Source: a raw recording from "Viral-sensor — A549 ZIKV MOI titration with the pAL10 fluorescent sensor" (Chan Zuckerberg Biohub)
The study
Live A549 human lung adenocarcinoma cells carrying the fluorescent Zika-virus sensor pAL10 were filmed on a Dragonfly confocal: one uninfected well and wells given Zika virus at MOI 0.2, 1 or 5, with 16 fields per condition. It is part of a viral-sensor timelapse effort.

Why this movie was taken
It is one field of the MOI 1 well (05), not chosen for what it shows. Left: sensor fluorescence (GFP readout, white). Right: label-free phase of the same field, one plane. From general knowledge, not the record, such sensors are anchored in the endoplasmic reticulum and move into the nucleus once the viral protease cuts them. 100 frames, 30 min apart, 0 to 49.5 h after the first frame; time since infection is not recorded. 0.412 µm per pixel. Fluorescence is a projection that may not span the full cell depth, shown at fixed contrast with gamma 0.7; the brightest parts can saturate. Bleaching, drift and focus are uncorrected. Fields of one well can overlap, so they are not independent replicates.

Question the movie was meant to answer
Does the sensor's brightness or location within cells change over time at this virus dose, in which cells and when, and does cell appearance in phase change?

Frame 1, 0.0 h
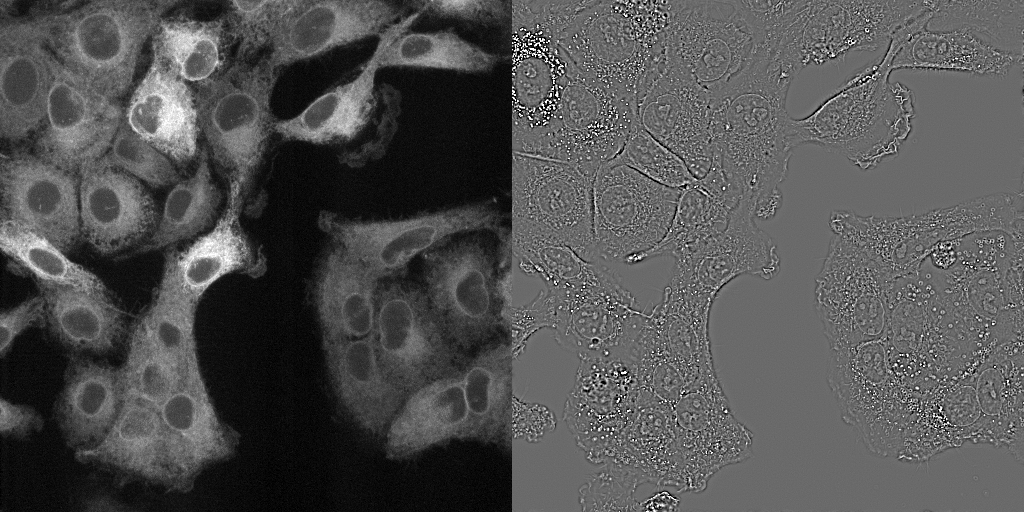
These A549 lung epithelial cells carry pAL10, a reporter for Zika virus protease activity. In sensors of this type, an ER membrane anchor holds the fluorescent protein in the cytoplasm. Zika translates its polyprotein at the ER, where the viral protease NS2B-NS3 assembles. If it cuts the sensor, the released fragment should enter the nucleus, so a rising nucleus-to-cytoplasm ratio would report viral protein production inside a cell. At MOI 1, random virus uptake would leave roughly a third of cells without an infectious unit in the first round, so responses should be staggered.

At this point the sensor looks uncut in essentially every cell. It fills a fine cytoplasmic meshwork and outlines the nuclear envelope, which is continuous with the ER, while nuclear interiors stay darker. The faint nuclear signal could be a little free reporter or out-of-focus ER. Brightness differs several-fold between neighbours, probably through unequal expression, so location will be a safer readout than intensity.

The cells look healthy: they lie flat in islands, and those bordering open space extend ruffled lamellipodia that hold little sensor. Some already contain many perinuclear granules, perhaps lipid droplets or lysosomes, so granularity alone cannot be taken as infection. Time since infection is unknown, so early, protease-silent infection remains possible.

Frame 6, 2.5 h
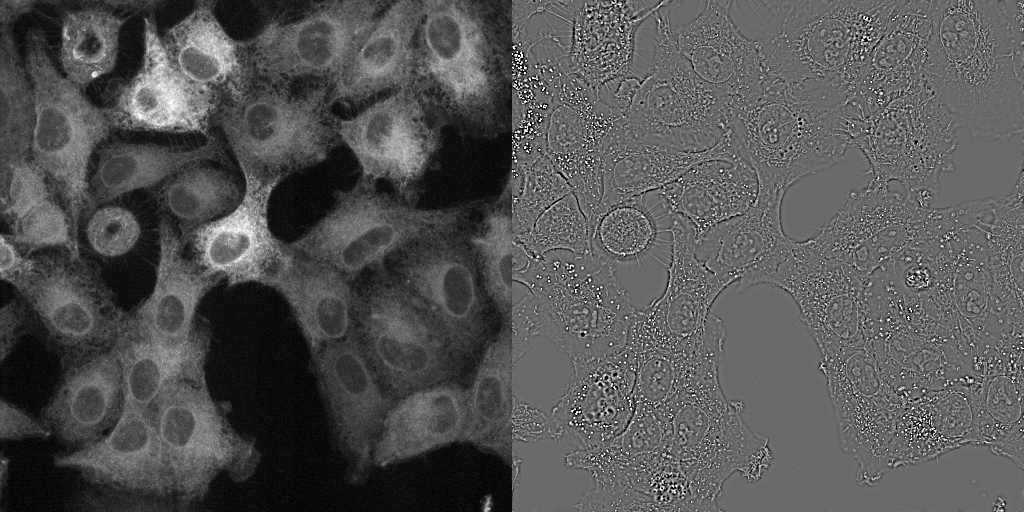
The culture is still growing and migrating, with no convincing sign of protease activity. In interphase cells pAL10 remains in the ER and around the nuclear rim. Small changes in nuclear brightness, as in the bright bridging cell, come and go and could reflect changes in cell height or focus.

That bridging cell reached the neighbouring island within 30 min, and a second edge cell swung across behind its lamellipodium, so the two islands are now joined. Actin-driven protrusion probably pulls the cells into the gap, with the ER following behind the thin leading edge.

One cell on the left divided: it formed a paired, figure-eight shape at 1.0 h, and its daughters then respread. Beside it, another cell has now rounded up on retraction fibres. Its dark centre probably marks chromosomes excluding the ER, and a rounded cell near the top may also be in mitosis. Nuclear envelope breakdown lets uncut sensor redistribute, so mitotic cells must be excluded when scoring nuclear signal. Rounding alone is not viral damage here.

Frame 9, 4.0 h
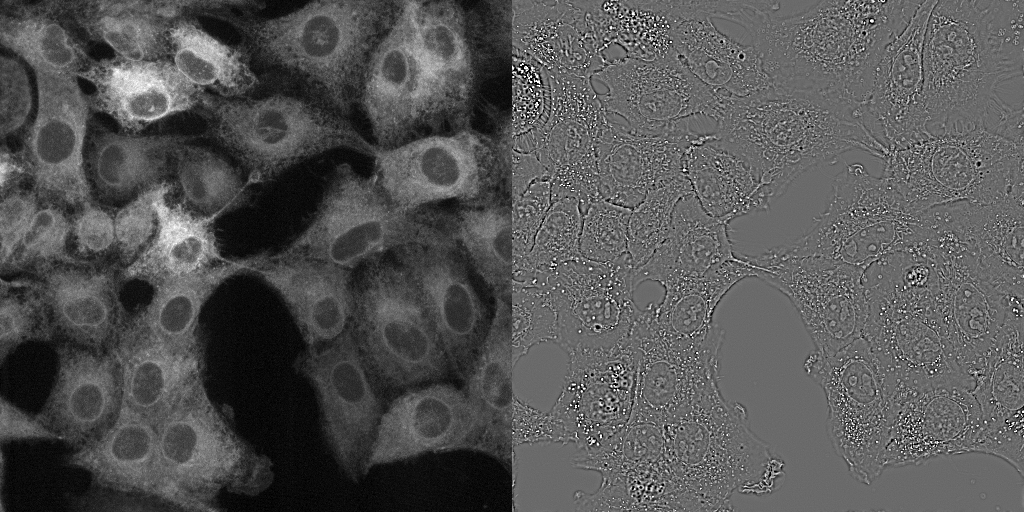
The cells are still dividing and moving, and pAL10 gives no convincing sign of viral cleavage. The rounded cell on retraction fibres had divided by 3.0 h, confirming mitosis. Its daughters have since begun to respread, but their sensor signal remains nearly uniform, without clear dark nuclei. The older sister pair beside them looked equally uniform at 2.5 h and now shows darker nuclei with bright rims. Nuclear contrast therefore seems to recover over a few hours, probably as daughters flatten and nuclei re-expand, so newly divided cells could also mimic cleavage. The rounded cell near the top has likewise apparently given two flattening daughters.

The bright bridging cell is losing its span: its upper arm thinned into a tether by 3.5 h, while the body shifted toward the new daughters, probably through actomyosin contraction outpacing adhesion. The lower link persists as a thin strand. Its nucleus remains darker than its ER, so this retraction looks like ordinary motility, not viral injury.

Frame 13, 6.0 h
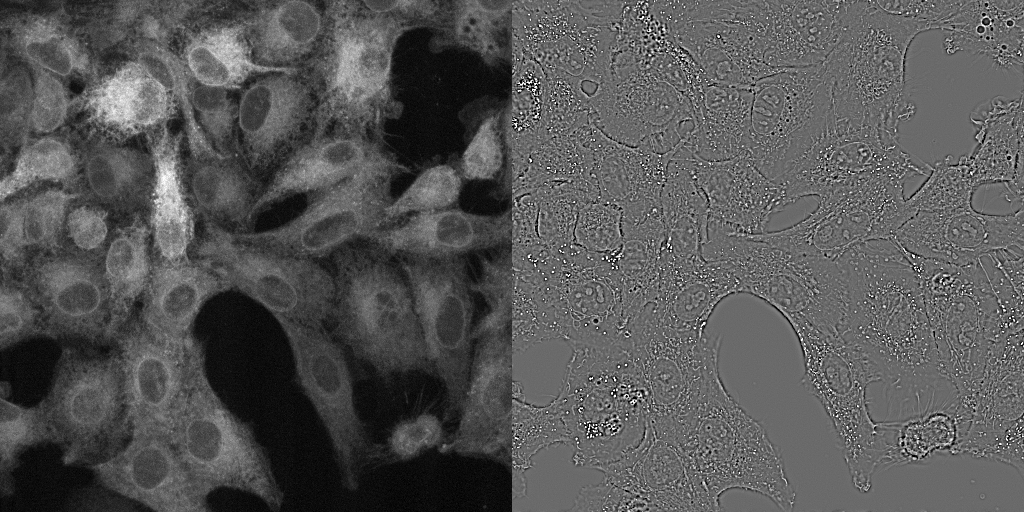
The islands are remodelling quickly through division, contraction and spreading, and pAL10 still shows no convincing sign of cleavage. The flat cell spanning the upper gap went through mitosis: a fold crossed its nucleus at 3.5–4.0 h, and by 4.5 h it had rounded on retraction fibres with a dark bar, probably the metaphase plate, inside its sensor signal. Two unequal daughters lay there by 5.0 h, and both had rimmed, darker nuclei by 5.5 h, so exclusion can return within about an hour. Neighbours have closed much of the gap its rounding opened, while another opened to the right.

An edge cell at that new gap probably divided too: its nucleus was creased at 4.5 h, a figure-eight pair stood there at 5.5 h, and two compact, nearly uniform cells lie there now. Of the earlier daughters on the left, one has regained a nuclear rim while its sister remains round and uniform, so recovery varies between sisters.

The bright bridging cell is now a narrow strip. It and the contracted bright cell above show weaker nuclear contrast, probably because they are thicker. A lower edge cell has just rounded up; mitosis, contraction or injury remain possible.

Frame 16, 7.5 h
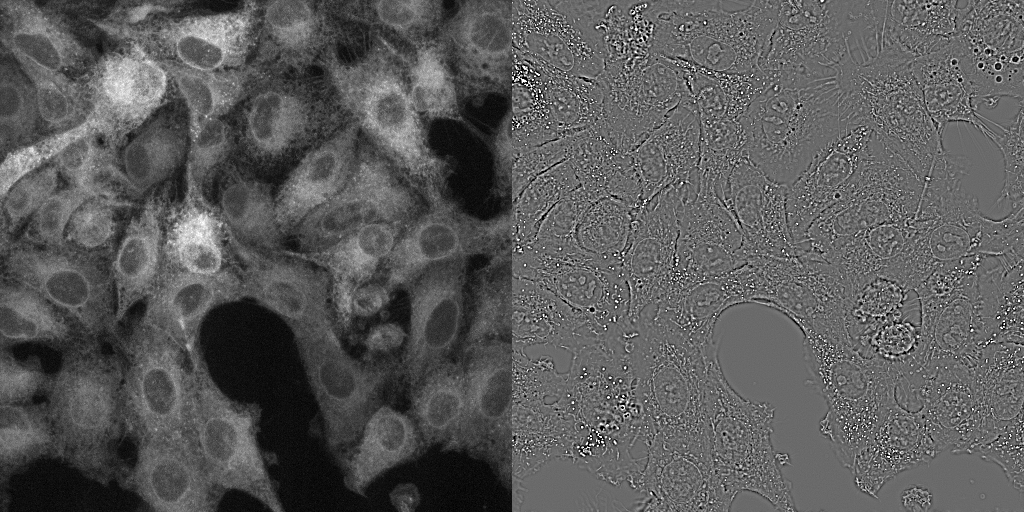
The cells keep dividing and closing gaps, with no convincing viral cleavage of pAL10. The lower edge cell that rounded at 6.0 h was in mitosis: two daughters stood apart by 6.5 h, and both have now respread with darker, rimmed nuclei. That recovery, within about 1.5 h, resembles the upper-gap pair and is faster than in the left-hand pairs, so "a few hours" is not a general rule; it probably depends on how fast daughters flatten.

A right-central cell has probably divided too. Its nuclear envelope was deeply creased at 6.0–6.5 h, as in prophase. By 7.0 h the rim had gone and dark patches, probably chromosomes excluding ER, lay in mottled sensor signal. Two compact, granular bodies stand there now; fragmentation by cell death is less likely but possible.

The bright bridging cell contracted into a compact body trailing a thin tail, yet its nucleus is again darker than its ER. That supports thickness, rather than cleavage, as the cause of its earlier low contrast.

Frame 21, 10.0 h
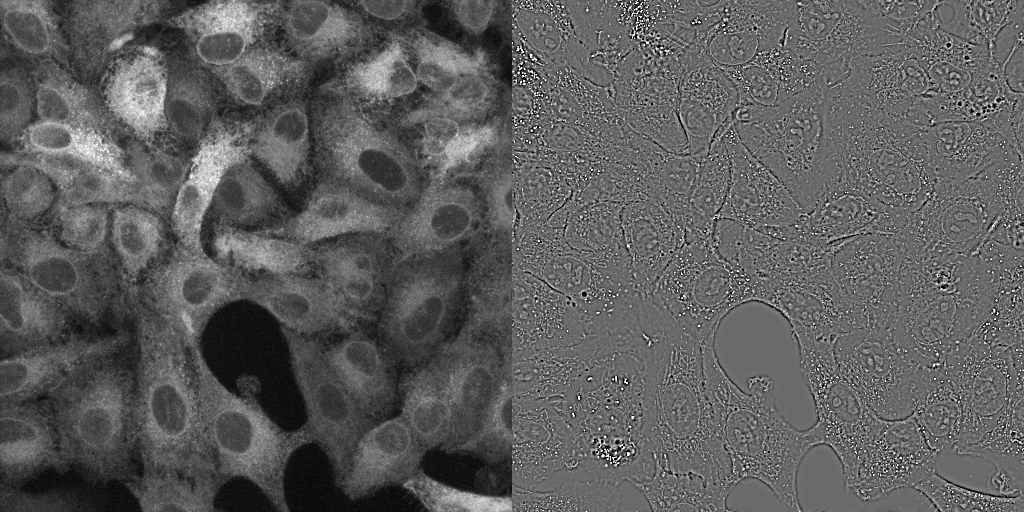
The culture is still dividing and sealing its gaps, and pAL10 gives no convincing sign of viral cleavage. A bright cell beside the right-hand gap went through mitosis quickly: it was flat with an intact nucleus at 8.0 h, then rounded on retraction fibres at 8.5 h, with sensor-rich ER massed beside a dark centre, probably chromosomes. Two compact daughters followed at 9.0 h and had rimmed, darker nuclei by 9.5 h, so sensor exclusion can return within about an hour. The gap has since been covered, and cells meeting across the lower channel have divided it into separate holes.

The compact right-central bodies had flattened into two cells by 8.0 h, which supports division over death. One daughter's nucleus looks lobed or split into several compartments, perhaps from faulty chromosome segregation; nothing ties this to virus.

The triangular neighbour above them drew out a long tail, then retracted it by 9.5 h and became a strip. The bright former bridging cell has elongated again, so its contraction was reversible, as expected of motility rather than injury.

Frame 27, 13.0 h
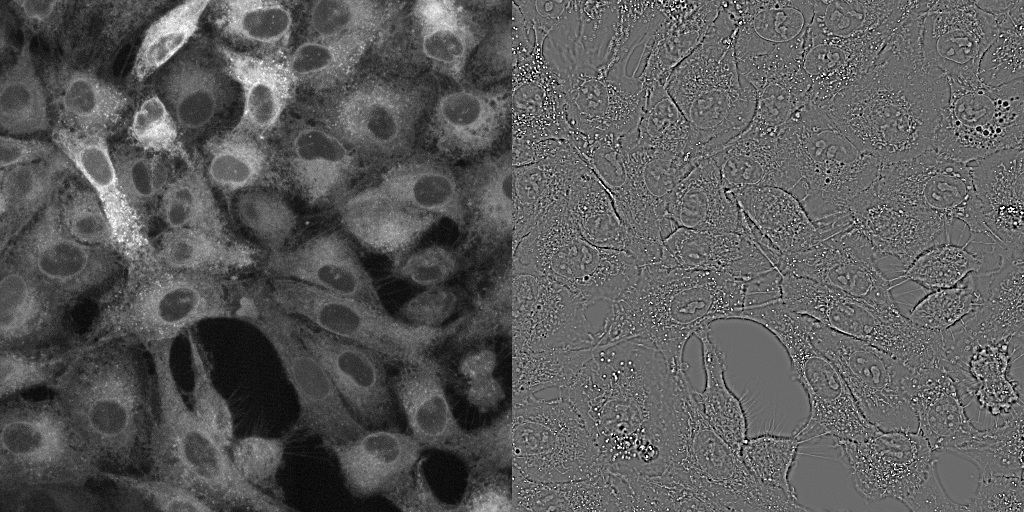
The culture is dividing briskly, and interphase cells still mostly exclude pAL10 from their nuclei, giving no convincing sign of viral cleavage. The bright upper-left cell had chromosomes standing out as a dark plate in sensor-rich cytoplasm at 10.5 h, two bodies by 11.0 h, and daughters that then spread unequally. At 12.5 h, two more cells had rounded, one at the central gap and one to its right; both are now pairs, still held by retraction fibres. Rounding probably reopened the gap by pulling the cell off the substrate.

The lower-right cell now forms two heavily blebbed lobes. Cytokinesis is plausible, but apoptosis is not excluded.

The former bridging cell migrated upward with a neighbour following. The follower's nucleus matched its cytoplasm at 12.5 h and is slightly darker now, so thickness may explain it.

An upper-right cell holds larger sensor-excluding droplets or vacuoles than before. Zika can cause vacuolation, but its granules were present earlier and its nucleus remains darker, so infection is unproven.

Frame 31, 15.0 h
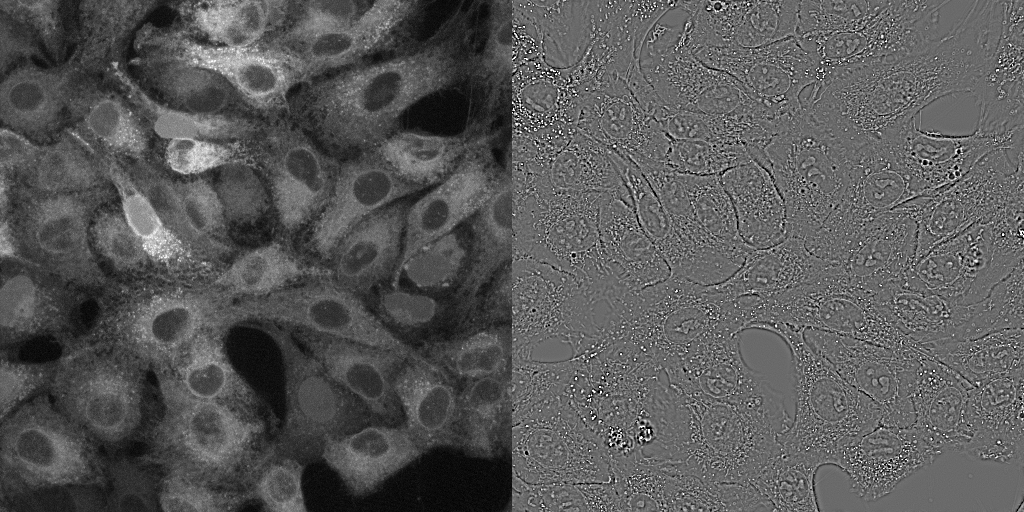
The first convincing sign of pAL10 cleavage has appeared in the small cell beside the bright lobed-nucleus cell, the same cell that followed the former bridging cell upward. Its nucleus rose from about 0.8 times the surrounding signal at 13.0 h to level at 14.0–14.5 h and about 1.2 times now, without rounding or division. Thickness might erase nuclear contrast, but should not readily make the nucleus brighter than its own cytoplasm. NS2B-NS3 is therefore probably releasing the fragment, which gathers in the nucleus. A left-edge cell, dark-nucleated at 11.5 h, filled over the same hours.

The bright elongated cell that crawled in from the left edge has also brightened steadily in its nucleus, to about its ER level, but that cell is contracting, so it remains a candidate.

The right-hand mitotic pair has flattened with smooth nuclei brighter than the surrounding cytoplasm. Earlier daughters were merely uniform, so cleavage is likely here, though recent division adds doubt. The blebbed lobes became two spread cells, making cytokinesis rather than apoptosis the better reading.

Most other nuclei stay dark, consistent with staggered infection, and the likely responders show no obvious damage.

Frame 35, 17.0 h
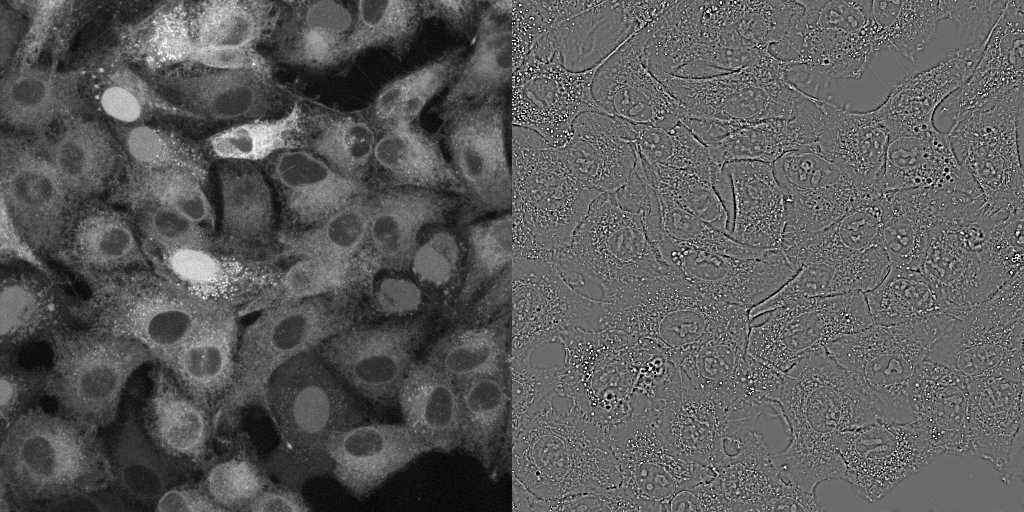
The viral protease now appears active in more cells. The bright elongated cell has gone from candidate to clear responder: its nucleus passed the ER level around 15.5–16.0 h and kept brightening, while its ER meshwork faded to scattered puncta. That exchange fits released fragment moving into the nucleus faster than uncut sensor is replaced. The puncta could be remodelled ER or lysosomal sensor. The former bridging cell, a different bright cell now near the top, still excluded sensor when last clearly followed at about 15.5 h.

The first responder has migrated toward the upper left, concentrating signal in its nucleus. Its left neighbour, now below it, and a dim lower-central cell have nuclei that clearly outshine their cytoplasm. The right-hand daughters remain nuclear-bright about 4 h after dividing, strengthening the case for cleavage over slow mitotic recovery.

The bright lobed-nucleus cell still excludes sensor, so high expression alone does not fill a nucleus. Responders remain attached; one right-hand daughter lies with large vesicles, but the heavily granular lower-left cell keeps a dark nucleus, so granularity does not track cleavage.

A protease-negative upper-right cell rounded at 16.0 h and apparently divided by 16.5 h; its two probable daughters now have lobed or compartmented nuclei, perhaps from imperfect segregation.

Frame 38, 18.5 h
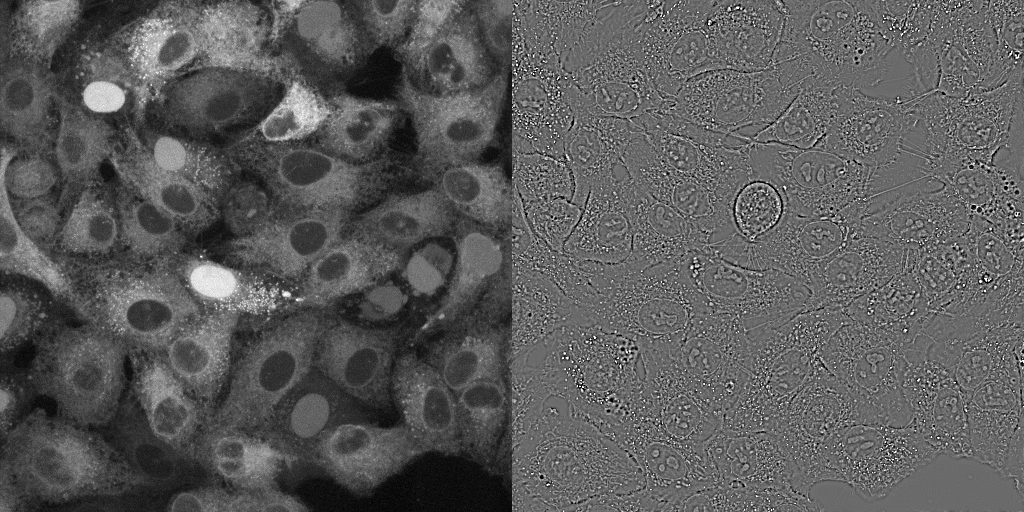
The protease response is persisting in the same cells rather than sweeping through the culture. The first responder at the upper left and the bright elongated responder keep intense nuclei above depleted ER. The elongated one's cytoplasmic sensor remains punctate, with a few larger clumps near its tail, possibly lysosomal or autophagic. A cell beside the right-hand daughters now shows a smooth, bright nucleus, but it came in from the edge, so its onset is unseen.

In both daughters the nuclei are notched against dimmer rounded compartments. In other work flaviviruses gather ER into perinuclear replication compartments [PMC10754076]; that such a compartment indents these nuclei is only a guess, since these cells also divided recently.

Many nuclei looked fuller at 18.0 h, then darkened together, including the bright lobed one, so a focus shift is likelier than cleavage.

Apparently uninfected neighbours still cycle: a left-hand cell rounded by 18.0 h and is now two daughters, and the dim central cell has just rounded, probably for mitosis.

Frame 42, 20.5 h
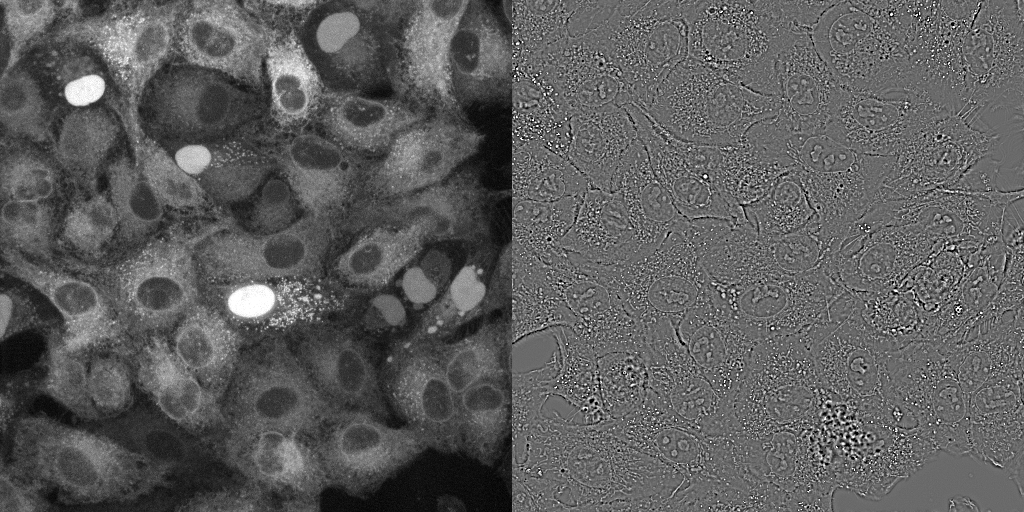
A cell with active viral protease has apparently died, the first responder to be lost. The dim lower-central cell still had its smooth, reporter-filled nucleus at 19.0 h, but by 19.5 h that signal had vanished and phase showed coarse, granular debris in its place. Losing soluble fragment this abruptly suggests membrane rupture, perhaps after apoptosis. Virus-induced death is likely but unproven from one cell.

Other responders persist. The first responder's left neighbour now has a brighter nucleus with scattered cytoplasmic puncta, and an upper cell's nucleus stands out above darker cytoplasm. Beside the right-hand daughters, the incoming cell's nucleus has shrunk and brightened, possibly early condensation. One daughter's nucleus remains indented by its dim compartment.

Cells without cleavage still divide: the central rounded cell gave two daughters by 19.0 h, now flattening. The heavily granular lower-left cell rounded by 19.5 h and apparently split by 20.0 h, further evidence that granularity alone is not damage.

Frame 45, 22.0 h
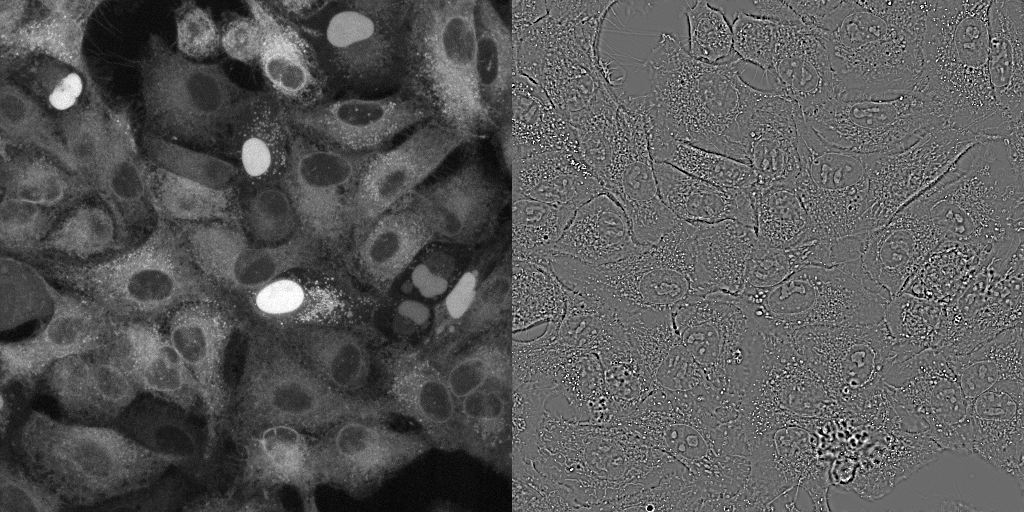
Viral protease activity remains confined to the known responders, whose nuclei are now being deformed more than newly filled. The responder with scattered puncta in the upper centre crawled past a dim, sensor-excluding neighbour. Its nucleus narrowed at 21.0 h, was notched at 21.5 h and is a smooth oval again now, so cells with cut pAL10 can stay motile, and squeezing during migration probably explains that change.

The upper-left cell, the first responder, had a smaller, notched nucleus by 21.5 h and now carries a deep crease; mechanical folding, a perinuclear viral compartment or early injury could each do this. The two right-hand daughters' nuclei have become strongly lobed around their dim compartments, while the incoming cell's nucleus has drawn into a strip, which suits compression at least as well as the condensation suggested earlier.

The left-edge responder kept a filled nucleus until 21.5 h, but its sensor is now spread evenly through an intact body with no nuclear outline. Nuclear envelope breakdown would do this, so it is probably entering mitosis.

A sensor-excluding cell at the top rounded by 21.5 h, reopening a gap, and is now two daughters. The dead cell's debris has compacted but remains uncleared.

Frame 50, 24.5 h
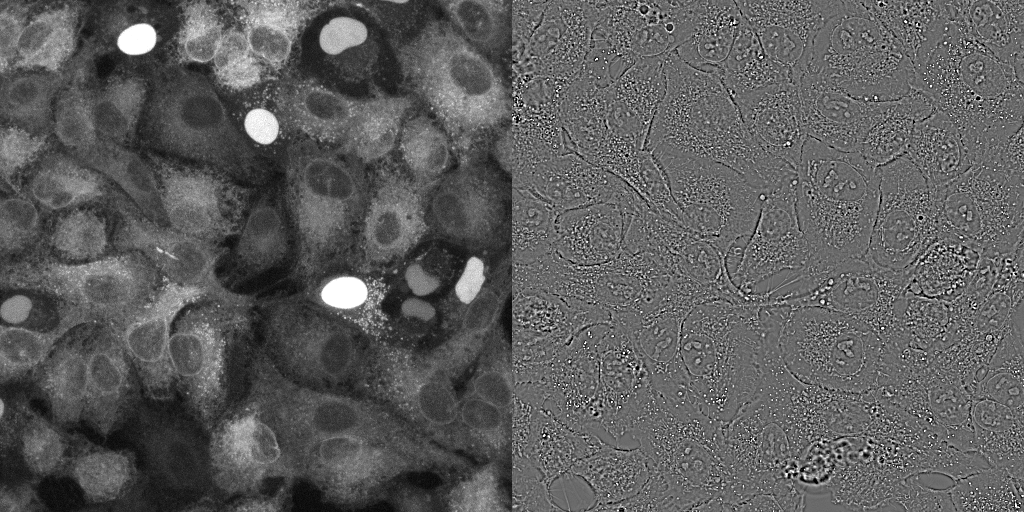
A protease-positive cell has apparently divided. The left-edge responder, whose reporter had spread through the whole cell at 22.0 h, was a sphere with even sensor at 22.5–23.0 h, and phase shows two adjoining bodies at 23.5 h. By 24.0 h a smaller, compact nucleus had re-formed and filled with reporter above dark, coarsely vesiculated cytoplasm. Released fragment therefore returns to the daughter nucleus within about an hour, and protease activity does not bar mitotic entry; the sister cannot be followed at the edge.

The other protease-positive cells are alive and mobile, and at least one nuclear deformation has proved reversible. The first responder's nucleus stayed small until 23.0 h, then re-expanded into a smooth oval as the cell migrated along the top, favouring squeezing over injury. The most intense responder also kept moving, with its punctate cytoplasm ahead of its nucleus. By contrast, the top responder's nucleus has become kidney-shaped around a dim perinuclear area, resembling the persistently indented right-hand nuclei. A viral replication compartment is possible, but pAL10 cannot identify one.

Cells without cleavage are still dividing: an upper-right cell split by 23.0 h and has respread, and a lower-left cell split by 24.0 h.

